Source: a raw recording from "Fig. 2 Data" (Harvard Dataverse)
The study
The authors measure how long fluorescent proteins take to mature in living cells. In this experiment (2014-02-16), three bacterial strains (E. coli, inferred) share one agarose microfluidic chip: mut1 and mut2 (inferred GFPmut1 and GFPmut2) and MG (inferred non-fluorescent parent MG1655, an autofluorescence control).

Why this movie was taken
It is one of 20 tracks cropped by the authors from five fields to follow cells over time; this is mut1, field 4, track 6. Promoter not recorded. The track is 100 µm long and 1.2 µm deep, with flow gutters at its ends (inferred). M9-based medium, logged 34.5 (°C inferred), 40x objective. Top panel: phase contrast, cells dark. Bottom: same place and time, GFP channel, brighter means more signal, including autofluorescence. 195 frames, one every 3 min (minutes inferred), 0 to 582 min; 0.099 µm per pixel. No stimulus or medium switch is recorded. Fluorescence was smoothed and background-subtracted per frame; uneven glow can remain. Contrast is fixed; bleaching is uncorrected. Loose cells outside the track may be another strain.

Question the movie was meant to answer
How do the cells in the track and their GFP-channel signal behave over time, and do cells differ from one another?

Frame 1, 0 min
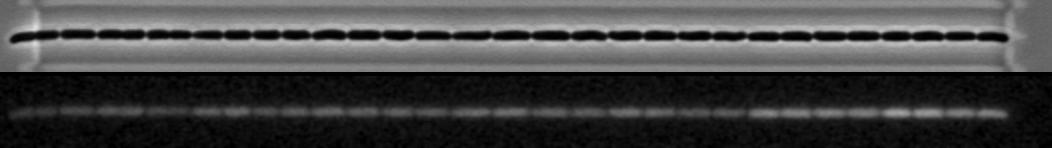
A single-file lineage of rod-shaped bacteria, inferred to be *E. coli* carrying GFPmut1, fills an agarose track. Nutrients reach every cell through the gel and the end gutters. Each rod elongates along its axis and divides at mid-cell, so growth anywhere in the file should push its neighbours outward until end cells spill into the gutters and wash away. Each cell's GFP level reflects synthesis and chromophore maturation, an oxygen-requiring step, set against dilution by growth, with bleaching as a further loss. With no recorded stimulus, the movie probes steady behaviour: how growth, inheritance and expression noise shape the signal.

The track is already full: roughly 27 cells, most about 3–4 µm long, lie pole to pole with constrictions or completed septa between them, and the cell at one end already reaches past the track mouth. The similar short lengths suggest regular division, though one frame cannot show growth. All cells give a weak signal, part of which may be autofluorescence. About eight cells at the opposite end are brighter, with a fairly abrupt step from their dimmer neighbours. Sisters stay adjacent here, so this block is probably a sub-lineage that inherited more GFP, although uneven residual glow could contribute.

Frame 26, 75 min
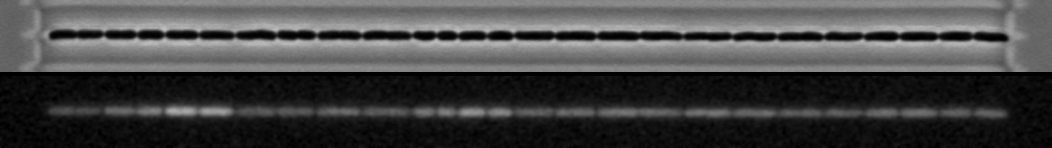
The lineage grows as a one-way conveyor, doubling about every 31 min on average but slowing from about 28 min at the start to about 36 min by the end of the interval. The cell at one end stays put while every other cell elongates and divides, pushing the file out of the opposite mouth. Movement is faster toward that exit because each cell is displaced by all the growth behind it. The file now consists entirely of descendants of the retained-end bright block, essentially of its last six or seven cells.

The bright patches travel with cells, which supports heritable GFP differences over fixed glow. The brightest starting cell divided twice, giving the four brighter cells near mid-track, which have dimmed by about a fifth and are visibly short: that family doubled only about every 45 min, against 31–35 min for the cells nearest the retained end. A neighbouring sub-lineage, typical of the bright block at first, brightened by nearly half after about 36 min into a sister pair that is now the brightest in the track, near the exit. It too had slowed, doubling in about 50 min, so weaker dilution may explain much of its gain, with or without faster synthesis. The cells at the retained end dimmed by about a quarter while their combined length rose more than fourfold, so new synthesis replaced most of what growth diluted.

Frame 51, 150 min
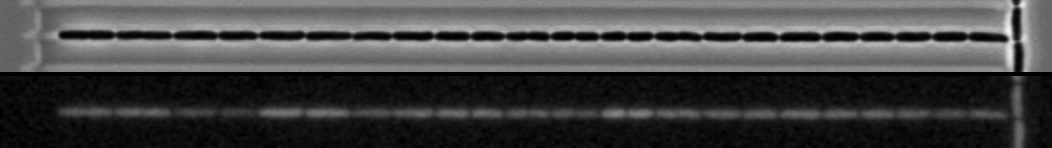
The lineage keeps growing as a one-way conveyor, and GFP differences can now be seen arising within a generation. Cells move outward in proportion to their distance from the fixed retained end, indicating broadly similar growth along the file and a doubling time near 35 min. About five cells next to that end gave rise to almost the whole current file. Both earlier bright groups left, the four mid-track cells dimming somewhat first, as dilution would produce. Two cells protruding from the mouth at 114 min were gone by 117 min, so loss is episodic.

One pair of sisters, born by 87 min and similarly dim at 99 min, apparently diverged. By 126 min one was brighter and the other dimmer, and each has since divided, leaving two bright cells beside two dim cousins. The two families lengthened equally, almost fourfold since 84 min, so dilution was the same and chance differences in GFP synthesis are likely; partitioning alone would show at birth. A separate sub-lineage formed the bright newborn pair past mid-track.

Loose, fluorescent rods now lie across the retained-end mouth; their strain is unknown.

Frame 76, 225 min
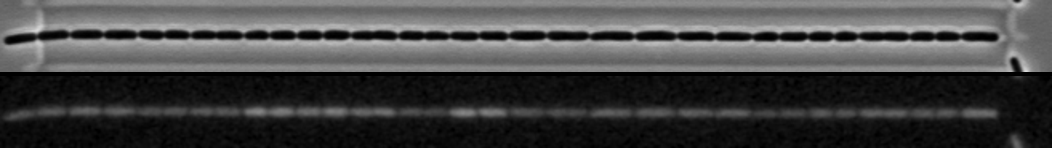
The lineage keeps elongating at a similar pace, doubling in about 33 min, but it has just lost its anchor. The end cell at the retained mouth began to creep outward late in the interval, protruding about 1 µm by 219 min, and had vanished by 222 min. Its brighter neighbour became the new end cell, about 2 µm inside the opening. Slow protrusion followed by sudden loss fits growth pushing the cell out and gutter flow probably pulling it free.

Outflow continues at the opposite mouth, where a cell now hangs out, as one did at 162 min before it was lost. The bright newborn pair of 150 min grew into a larger bright group and left by 201 min. A slightly bright cell at 186 min brightened by about a quarter by 204 min while dividing, and its four descendants have held that level, so synthesis first outpaced and then roughly matched dilution. A second pair behind them brightened from below average over the same period. A dim cell near the retained end produced four short, dim cells by 201 min; two have since brightened slightly, while two remain dim. GFP level thus persists for a generation or two, then probably drifts through expression noise.

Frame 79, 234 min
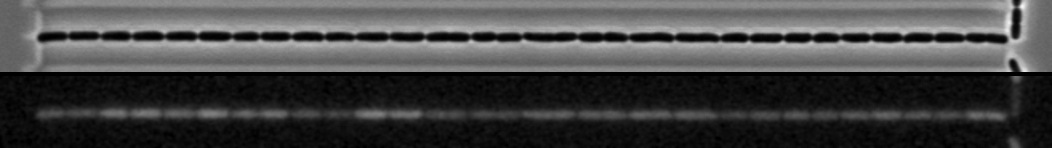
The lineage keeps its mainly one-way flow, with the brighter end cell taking over as the new anchor. Growth moved that cell only about 1 µm toward the retained mouth, where it slowed to a near stop, so losing its predecessor did not reverse the outflow. From the anchor to the five-cell bright group, the file lengthened about 20% in 9 min, again a doubling time near 33 min.

About six cells left by the exit. The first three went between 225 and 228 min, including one that had been wholly inside, leaving a short gap that growth refilled by 231 min. Gutter flow probably pulled them out together, perhaps because sister poles were still attached.

The GFP pattern travelled with the cells, bringing the bright group almost to the exit, with no clear brightening or dimming: 9 min is only about a quarter of a generation. Several longer mid-track cells are constricting toward division. The loose rods at the retained mouth remain of unknown strain.

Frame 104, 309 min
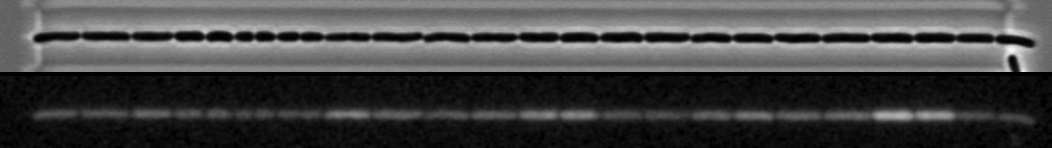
The lineage still doubles in about 34 min, but it now grows outward in both directions. Most cells still move toward the usual exit, but those nearest the retained mouth are being pushed out there. The brighter anchor had divided by 246 min. One daughter protruded and was lost between 264 and 267 min, and the other was protruding at 285 min and gone by 288 min. Another end cell already protrudes, so the file is no longer a one-way conveyor. The stationary point has shifted about 8 µm inward, to the bright pair. Losing end cells probably lowered resistance there, with gutter flow perhaps helping.

That bright pair traces to a cell that was dim at 258 min, beside its probable sister. It brightened by 270 min and its signal had nearly tripled by 285 min as it divided, while the sister's descendants stayed dim. It did so while elongating at a normal rate, and the pair has kept its brightness while elongating about 1.7-fold since 285 min, so slow growth cannot explain the rise: GFP synthesis and maturation must have outrun dilution, then offset it. Chance expression again seems likelier than unequal inheritance.

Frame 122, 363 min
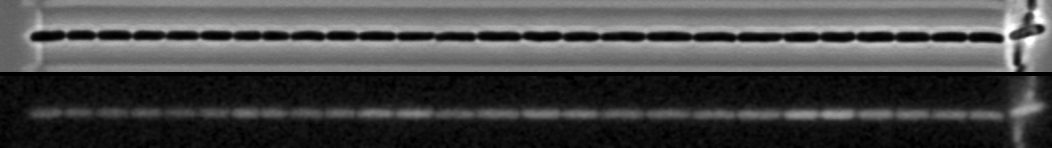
The lineage doubles about every 31 min and divides outward from a point just inside the retained mouth, so that family is replacing all others. The bright pair became four cells by 327 min and about eight by 354 min. Their dim neighbours on the mouth side were lost by 345 min, so the bright pair's descendants now form that end. The still point lies about 12 µm inside the mouth. The whole current file descends from roughly seven cells present at 309 min, while the mid-track bright pair made four cells and left through the usual exit by 354 min.

GFP differences have narrowed. The bright family has dimmed by about 30%, far less than nearly two doublings of pure dilution would produce, so synthesis probably continued at a lower rate once its burst ended. Its innermost pair remains brightest, while its cousins approach the file's average, as expected if expression drifts.

Loose rods crowd the mouth; the tilted one is probably a just-expelled family member.

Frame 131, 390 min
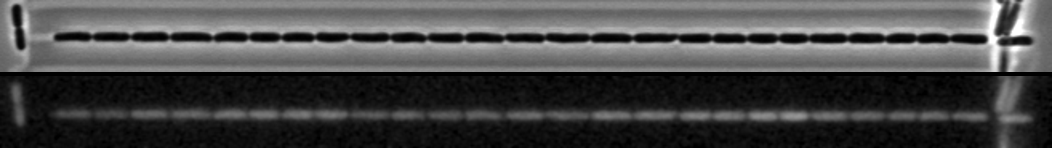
The lineage completes about one more generation without changing regime: it doubles in roughly 31 min and spreads both ways from a still point about 12 µm inside the retained mouth. Roughly 13 of the cells present at 363 min account for the whole present file; the rest, or their daughters, left. At the retained mouth the end cell protruded at 372 min and was outside by 378 min. Its neighbour then divided, and the outer daughter had apparently detached by 387 min, supporting loss cell by cell as growth pushes and gutter flow probably pulls. Rods now also lie outside the usual exit, perhaps expelled kin.

GFP differences pass through division while fading. The brightest pair made four cells by 381 min; the daughters of the member nearer the retained mouth remain brighter than their cousins, a difference already visible by 372 min, before division. All four stand out less than their parents, so synthesis probably lags dilution. The four moderately bright cells near the exit descend from two mid-track cells.

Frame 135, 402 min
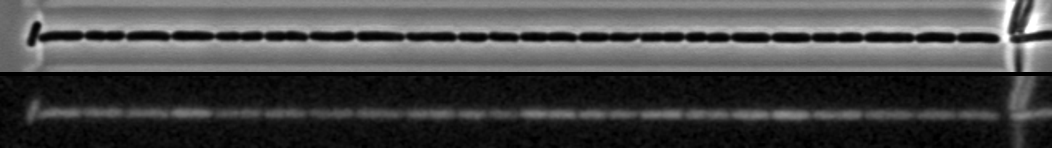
The lineage keeps its two-way flow, and growth alone nearly sets how fast it loses cells. The stretch between the moderately bright four and the brightest pair lengthened about 30% in 12 min, a doubling time near 31 min. This pushes cells at the usual exit outward by roughly one cell length every 3 min, and the four outermost left about one per frame. The moderately bright four are now the exit end.

The retained mouth, only about 15 µm from the still point, releases cells more slowly. The detached daughter seen at 390 min was gone by 393 min. Its neighbour protruded at 396–399 min, then slipped out undivided by 402 min, moving farther than the cell behind it and leaving a gap. Growth therefore probably ejects it partway, and flow pulls it free.

Several mid-track cells are constricting, and at least one has divided. GFP ranking barely changed: the brightest pair stays brightest while elongating, so synthesis probably offsets much of its dilution.

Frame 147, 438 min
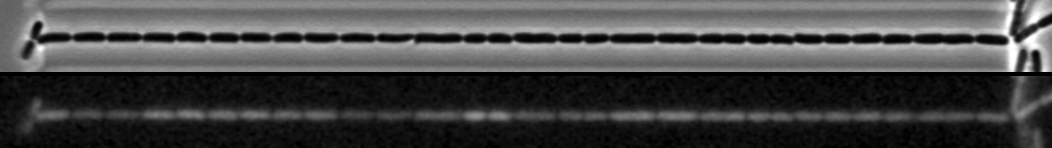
The lineage keeps its two-way flow, doubling every 31 min or so, and now a new branch of the old bright family is the brightest. The stretch from mid-track to the innermost bright descendants lengthened about 2.2-fold in 36 min. Roughly 14 of the cells present at 402 min founded the present file. The moderately bright four had all left by 414 min, while the retained mouth lost only about four cells over the interval, one at a time.

The former brightest pair became four cells that now stand out only modestly, so synthesis fell short of dilution. Meanwhile, one of their moderately bright cousins divided by 408 min. One daughter was already slightly brighter and has held its level while elongating more than twofold, whereas its sister dimmed by about a quarter; the first daughter's own two daughters now lead the file. Both sisters elongated equally, so unequal dilution cannot explain the gap. Unequal inheritance might have started it, but chance differences in synthesis probably widened it.

A loose rod lodged outside the usual exit constricted by 432 min and divided, showing that cells there can still grow despite the flow.

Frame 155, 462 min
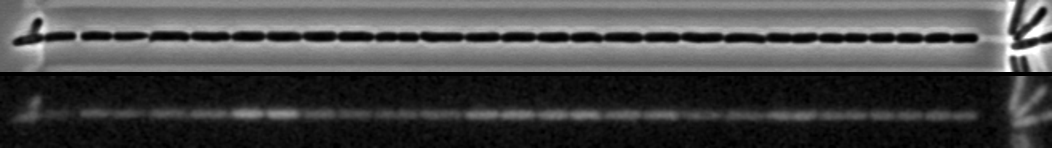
The lineage keeps spreading both ways from a still point about 16 µm inside the retained mouth. The stretch between two traceable boundaries lengthened about 1.6-fold, a doubling time near 34 min. The four cells left at the retained end, on both sides of the still point, have all divided between 453 and 462 min, probably because they were born at similar times.

Loss stays uneven. The usual exit shed about nine of the cells present at 438 min, including all six moderately bright ones; the last three went between 453 and 459 min, farther than growth alone would carry them, so flow probably pulled. The retained mouth lost only three, one each by 441, 453 and 462 min.

The brightest pair travelled about 21 µm outward and stayed brightest while elongating about 1.4-fold, so synthesis largely offset dilution. Two moderately bright cells past mid-track became four similar daughters. Near the still point, one cell became slightly brighter than its neighbours from about 447 min, and its two daughters keep that small difference.

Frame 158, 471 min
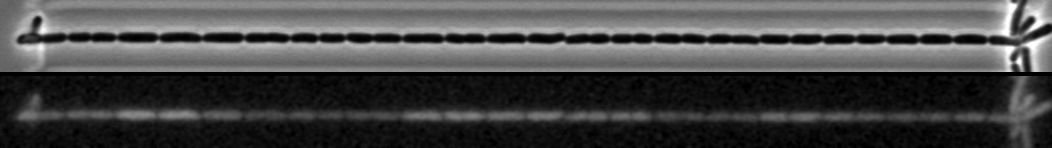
The lineage keeps its pace, but growth and loss are briefly out of step at both mouths. The brightest pair lengthened about 1.2-fold in 9 min, a doubling time near 32 min, while being carried about 11 µm outward. The still point is now a boundary roughly 23 µm inside the retained mouth, deeper than the 16 µm noted before, beside the slightly brighter sisters.

At the usual exit, about three track cells left by 468 min. One was still there in phase contrast at 465 min but already missing from the paired GFP image, so it probably went within the short delay between exposures: far too fast for growth, so flow likely pulled it. The gap left at 468 min was refilled by 471 min. The retained mouth lost none; growth pushed its end cell across the empty stretch and in among the loose rods, which rearranged as it arrived.

GFP ranking held, so synthesis still offsets most dilution. A dim cell near the still point has divided into similarly dim daughters.

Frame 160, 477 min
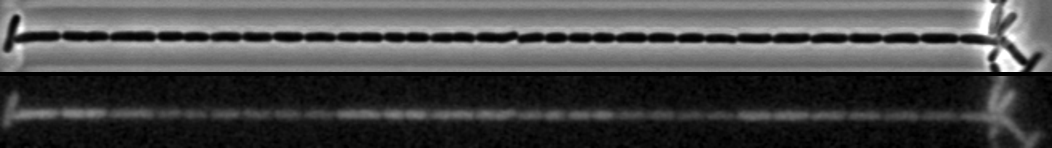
The lineage keeps growing in both directions, and loss has caught up with growth. With a roughly 2–3 µm whole-track shift at 477 min subtracted, the still point remains about 23 µm inside the retained mouth, at the edge of the slightly brighter sisters. From there to the brightest pair, the file lengthened about 1.13-fold in 6 min, a doubling time near 35 min, carrying that pair about 8 µm outward.

At the usual exit, the three dim cells ahead of the pair left. By 474 min the last of them had separated from the pair by a small gap, so flow probably added a pull to growth's push; the brightest pair is now the exit end.

The retained mouth lost its end cell by 474 min, and a rod newly angled outside may be that cell. Its neighbour, left just inside, grew back into the opening by 477 min.

The brightest pair stands out less at 477 min, possibly through dilution, though a focus change could contribute.

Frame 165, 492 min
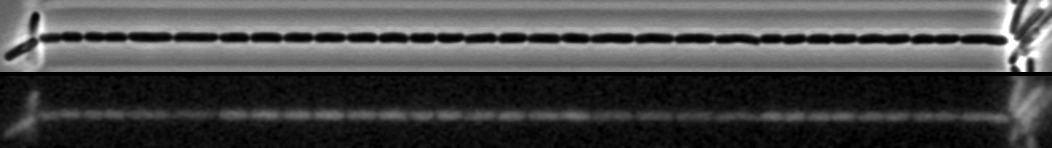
The lineage keeps doubling about every 34 min and has now flushed out its brightest sub-lineage, so GFP differences along the file have narrowed through cell loss rather than synchronised expression. The outer cell of the brightest pair left the usual exit by 480 min. Its sister divided by then, and both daughters were gone by 483 min. Three more cells from the pair's inner side, two of them new sisters, left by 489 min. A rod tilted outside at 492 min is probably the next cell just after ejection, since growth alone would have carried it there.

The retained mouth lost only two cells, by 480 and 489 min, and growth refilled the opening each time. The still point stays about 23 µm inside. The slightly brighter sisters beside it have divided, or nearly so, and their daughters keep the small difference.

The broad, moderately bright block lengthened about 1.3-fold but dimmed by less than a tenth, where dilution alone would have removed about a quarter, so synthesis and maturation probably offset most of it. Its sharp boundaries with dimmer neighbours moved with the cells, again favouring inherited differences over uneven glow.

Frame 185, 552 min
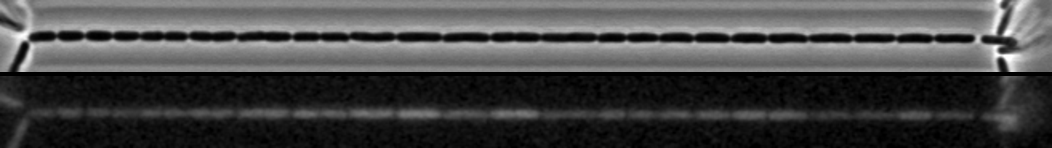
The lineage doubles about every 33 min, and in two generations four dim cells have taken over most of the track. That dim block lengthened about 3.7-fold into roughly 15 cells. It spread both ways because the still point now lies within it, about 35 µm inside the retained mouth rather than 23 µm. It also grew slightly faster than its neighbours, doubling in about 31 min against 34 min or more. The slightly brighter sisters' family was therefore pushed out through the retained mouth, and most of the moderately bright block left by the usual exit.

The GFP ranking has reversed. One initially dim cell divided by 501 min; one daughter brightened strongly by 522 min, and its two daughters now include the brightest cell. The other daughter brightened less, and its pair stayed alike until about 540 min, then split into one brighter and one dimmer cell by 549 min. The former bright block's survivors now stand out less. This family grew at least as fast as the rest, so chance synthesis probably reshuffles levels within two generations.

Both mouths still lose cells episodically, and growth refills the gaps. The loose crowd beyond the retained mouth has thinned, probably cleared by flow; the end cell there has now separated and is slipping out.

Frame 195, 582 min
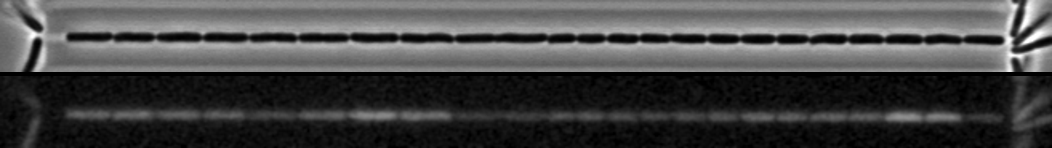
The lineage ends the movie in the same regime: it doubles about every 32 min and spreads from a still point roughly 32 µm inside the retained mouth, after allowing for a 1–2 µm whole-track shift. The stretch between the two bright groups' outer edges grew about 1.9-fold, so about twelve cells present at 552 min founded the present file. The retained mouth lost about six cells singly; the usual exit lost far more, and its two outermost cells left between 576 and 582 min, leaving a small gap. A tilted rod lodged outside the retained mouth kept elongating.

GFP ranking reshuffled again. The brightest cell's daughters faded to moderate, while the neighbouring bright cell's daughters stayed bright; the latter's dim sister produced daughters still mostly dim. Near the retained mouth, one of two similar neighbours brightened by 567 min and became a pair that is now the brightest, while the other's daughters kept their moderate level. Both neighbours nearly doubled in length, so they diluted alike and their synthesis must have differed. Growth is therefore fairly steady, whereas GFP levels are inherited only briefly, probably because synthesis fluctuates between cells.

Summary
A file of rod-shaped bacteria grows fairly steadily in the track while its members are constantly replaced. Each cell elongates and divides, pushing its neighbours toward the mouths, where growth and probably gutter flow remove end cells. The file doubled every 28–36 min throughout, so the track stayed nearly full, although single families at times grew clearly slower or faster.

Until about 207 min, a nearly stationary cell at one mouth sent almost all growth out of the other. That cell then crept outward and vanished between 219 and 222 min; its neighbour held briefly, but that cell's family was lost by 288 min. Flow became two-way, and the still point lay about 8 µm inside the retained mouth at 309 min, 23 µm at 471 min and 32 µm at 582 min. A few cells near it repeatedly founded the whole file.

GFP signal stayed weak and patchy. Bright families arose, kept their level for about one or two generations, then faded or were expelled, as at 309–363, 438–483 and 522–582 min.

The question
The movie answers most of this. Growth and turnover are clear: traceable boundaries separate steadily, and cells leave both mouths regularly from about 264 min. Cells clearly differ in GFP-channel signal, because sharp bright–dim boundaries travel with them (0, 234, 402, 471 and 582 min), which uneven glow would not do. Relatives usually start alike, yet some sisters diverge (99–126, 408–438 and 540–552 min). A cell's signal correlates with its ancestor's at 0.68 after 30 min but only 0.29 after 60 min and 0.17 after 90 min, so differences are inherited only briefly.

Most of the signal is GFP: two non-fluorescent parent tracks from the same chip, shown at the same contrast, average about 8–9 display counts against 33 here. Autofluorescence is thus roughly a quarter of the mean and under half of most dim cells. The file's mean signal rose and fell without a steady decline, so bleaching does not dominate. The cause of the differences remains open: fluctuating synthesis is likely, but this track cannot separate synthesis from maturation, and it does not measure maturation time.

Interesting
First, sister cells diverge in GFP after looking alike. In three cases relatives or neighbours grew equally (99–126, 408–438 and 552–582 min), so dilution cannot be the reason and fluctuating synthesis is likely. Growth matters elsewhere: the brightest families before 75 min doubled in only about 45–50 min, so weaker dilution may have kept them bright. A second, differently coloured reporter on an identical promoter would separate gene-specific bursts from whole-cell variation; counting transcripts would test bursts directly.

Second, flow switched from one-way to two-way after the anchor cells were lost, and the still point moved inward. The switch is clear; its mechanism is a guess. Wall adhesion, a constricted mouth or unequal gutter flow could hold one end. Reversing the flow, or removing the end cell by laser, would distinguish these.

Third, position seems to matter more than growth rate for which lineage survives: four dim cells near the still point took over most of the track between 492 and 552 min. They doubled in about 31 min against 34 min or more for their neighbours, a modest edge that position then amplified. Models of single-lane open channels likewise give central cells the long-lived lineages and weaken the effect of fitness differences [PMC10718426]. Mixing two equally fit marked strains across many tracks would test it.

